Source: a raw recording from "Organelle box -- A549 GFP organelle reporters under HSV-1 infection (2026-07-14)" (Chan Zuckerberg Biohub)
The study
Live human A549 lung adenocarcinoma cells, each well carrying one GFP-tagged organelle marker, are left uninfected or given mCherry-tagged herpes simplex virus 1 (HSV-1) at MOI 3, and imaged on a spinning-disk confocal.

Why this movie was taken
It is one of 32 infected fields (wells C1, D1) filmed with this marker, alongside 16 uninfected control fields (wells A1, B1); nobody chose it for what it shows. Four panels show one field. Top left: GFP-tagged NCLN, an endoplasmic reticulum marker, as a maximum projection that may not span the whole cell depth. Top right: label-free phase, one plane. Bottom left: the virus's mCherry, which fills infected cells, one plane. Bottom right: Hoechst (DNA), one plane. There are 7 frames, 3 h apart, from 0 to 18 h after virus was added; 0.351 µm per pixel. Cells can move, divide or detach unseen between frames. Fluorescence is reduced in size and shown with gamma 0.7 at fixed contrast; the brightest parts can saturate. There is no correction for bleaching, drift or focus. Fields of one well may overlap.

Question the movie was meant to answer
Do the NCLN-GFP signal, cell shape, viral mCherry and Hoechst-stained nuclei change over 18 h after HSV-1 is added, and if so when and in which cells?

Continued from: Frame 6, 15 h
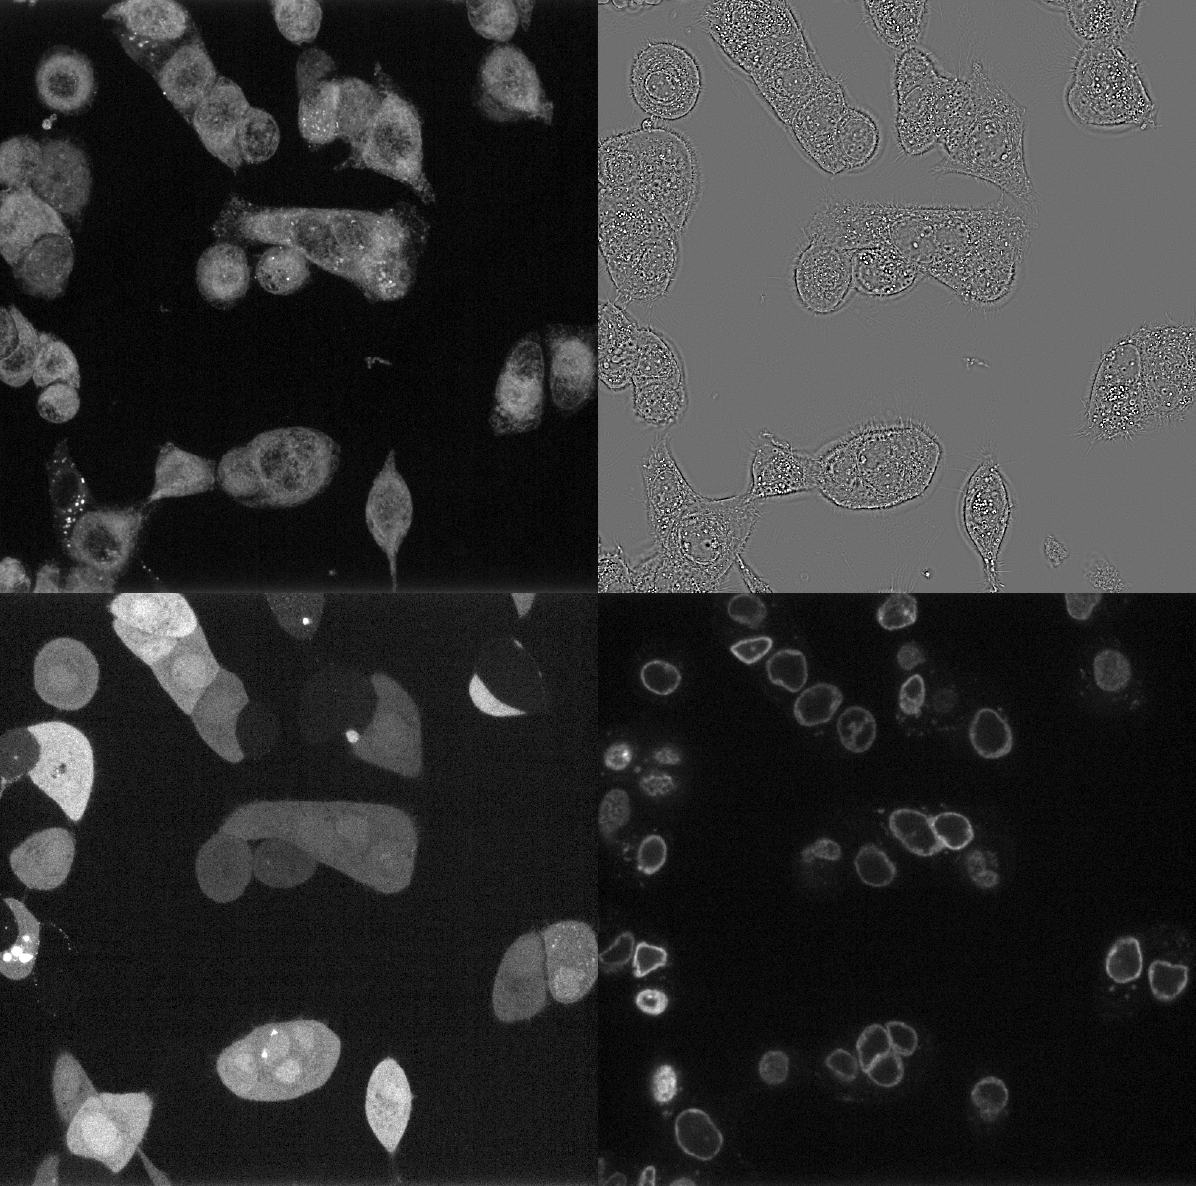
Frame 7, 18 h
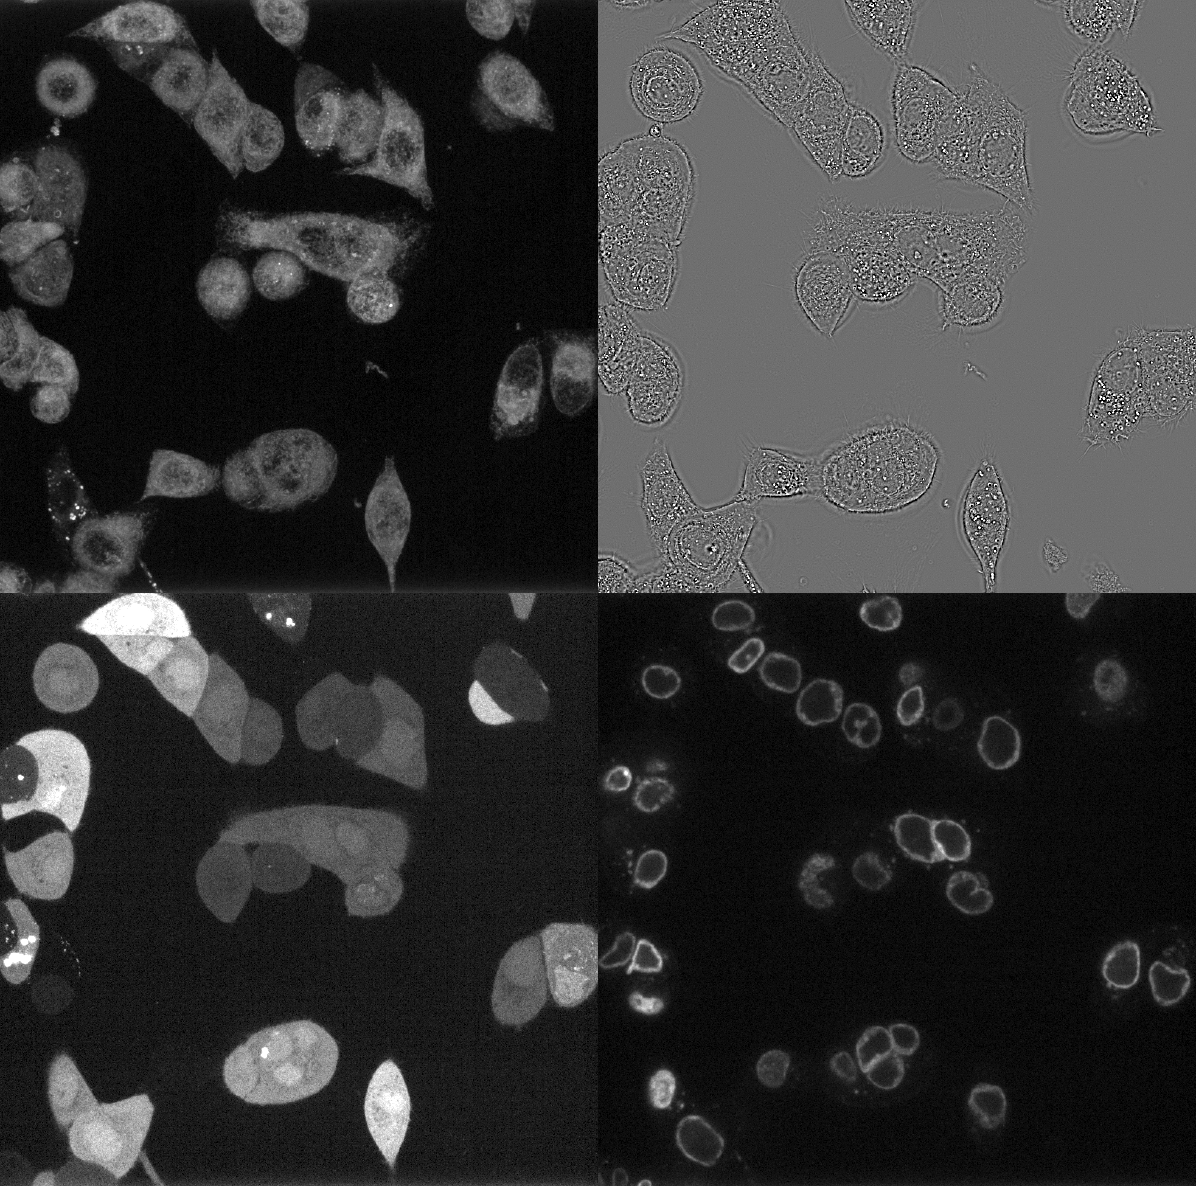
The last slow cells now switch on viral expression, so infection reaches nearly the whole field: about 93% of the cell-covered area is above background. The cell ending the upper-left chain, whose nucleus hollowed at 15 h while its mCherry was barely detectable, is now clearly positive, as are the two previously dark cells of the upper cluster. This supports nuclear remodelling running ahead of visible reporter; fluorophore maturation probably adds to the lag. In the left cluster, the dim neighbour enclosed by the earliest expresser now shows a rimmed nucleus, while one wedge-shaped cell there remains mCherry-dark.

In the central island, the right end rounds into a separate cell with its own border in NCLN and phase, a lobed nucleus and mCherry puncta, so its earlier continuity was probably overlap or tight packing. The lobe of the lower body is likewise set apart by a fine mCherry-poor seam. The three-nucleus remainder shows no internal border and is still the best fusion candidate.

The ER remains around nuclei, but NCLN per cell-covered area is now about 54% of its 0 h level, against about 70% in uninfected fields. Bleaching and dilution can therefore account for only part of the dimming; reduced host synthesis is a likely contributor. Most infected cells stay attached without obvious lysis. One small left-edge cell has a compact, bright nucleus, but so did its cluster at 0 h, so stress or death there need not be viral.

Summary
HSV-1 takes over these A549 cells one by one, loosening them first and then remodelling their nuclei. At 0 h the cells form flat islands with an NCLN-labelled ER around textured oval nuclei and no mCherry. One cell is barely positive at 3 h. At 6 h that cell and a second express clearly and have Hoechst-rimmed nuclei, while the islands break up and many cells round. Cell cover falls from about 55% of the field to 38% at 6 h and 29% at 18 h, whereas uninfected cells spread to 75–86%. By 9 h viral expression is widespread, and by 18 h it reaches nearly every cell, though levels still differ greatly between neighbours. Chromatin margination spreads from 6 to 18 h, probably because viral replication compartments fill the nucleus and press host chromatin against the envelope, as seen in other cells (PMC6832731). The ER dims but stays around these nuclei. Part of the lower cluster becomes one three-nucleus body by 9 h and remains so; its adjoining lobe and the central island's end cell prove separate at 18 h. Most infected cells are still attached, without obvious lysis.

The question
All four readouts change, and uninfected fields filmed the same way separate most of this from normal behaviour. mCherry is marginal in one cell at 3 h and strong in few at 6 h; it covers about 58% of cell area at 9 h and 93% at 18 h. Rimmed nuclei are about a quarter of those measurable at 6 h and most from 12 h, including in dim cells; control frames show at most one. Cell shape changes by 3–6 h, through loosening and rounding, mostly before mCherry is clear. Controls spread instead, so this belongs to infection, although the field cannot say which viral step causes it. Some positive cells later extend processes. NCLN keeps its broad distribution but dims in early and late cells alike, to about 54% of its starting level against about 70% in controls. The excess loss emerges from about 12 h, is shared by the two other infected fields, and does not track mCherry level. Host shutoff, which removes cellular mRNA at roughly 30% per hour in fibroblasts (PMC7925104), is a likely cause; the movie does not test it.

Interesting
Margination and reporter level come apart in both directions. The cell ending the upper-left chain remodels its nucleus at 15 h with almost no mCherry. A lower-left cell, with NCLN puncta and a bright, irregular nucleus from 0 h, turns dimly mCherry-positive at 12 h and strongly by 15–18 h, yet its nucleus stays bright and clumped. It may have been stressed before infection. I am fairly sure of the first case and less sure of the second; staining for ICP4 and ICP8 would test both.

The lower body's lobe has about twice the mCherry of the rest at 9 h and nearly the same by 15 h, which could pass for mixing after fusion. The NCLN border persists and an mCherry-poor seam shows at 18 h, so neighbours probably just rose in parallel. Equal reporter is thus weak evidence of fusion. Photobleaching the three-nucleus part, or blocking glycoprotein B, would test whether it is a true syncytium.

Two early expressers, the left-edge cell and one at the upper right, curve as bright crescents around much dimmer neighbours from 9 to 18 h. The upper-right cell was a disc with a rimmed nucleus at 6 h, but no nucleus is in focus in its crescent afterwards. They may be wrapping around or slipping beneath neighbours that received less virus or restrict it. The contrast is certain and the cause is not; full-depth imaging and viral genome counts per cell would help.

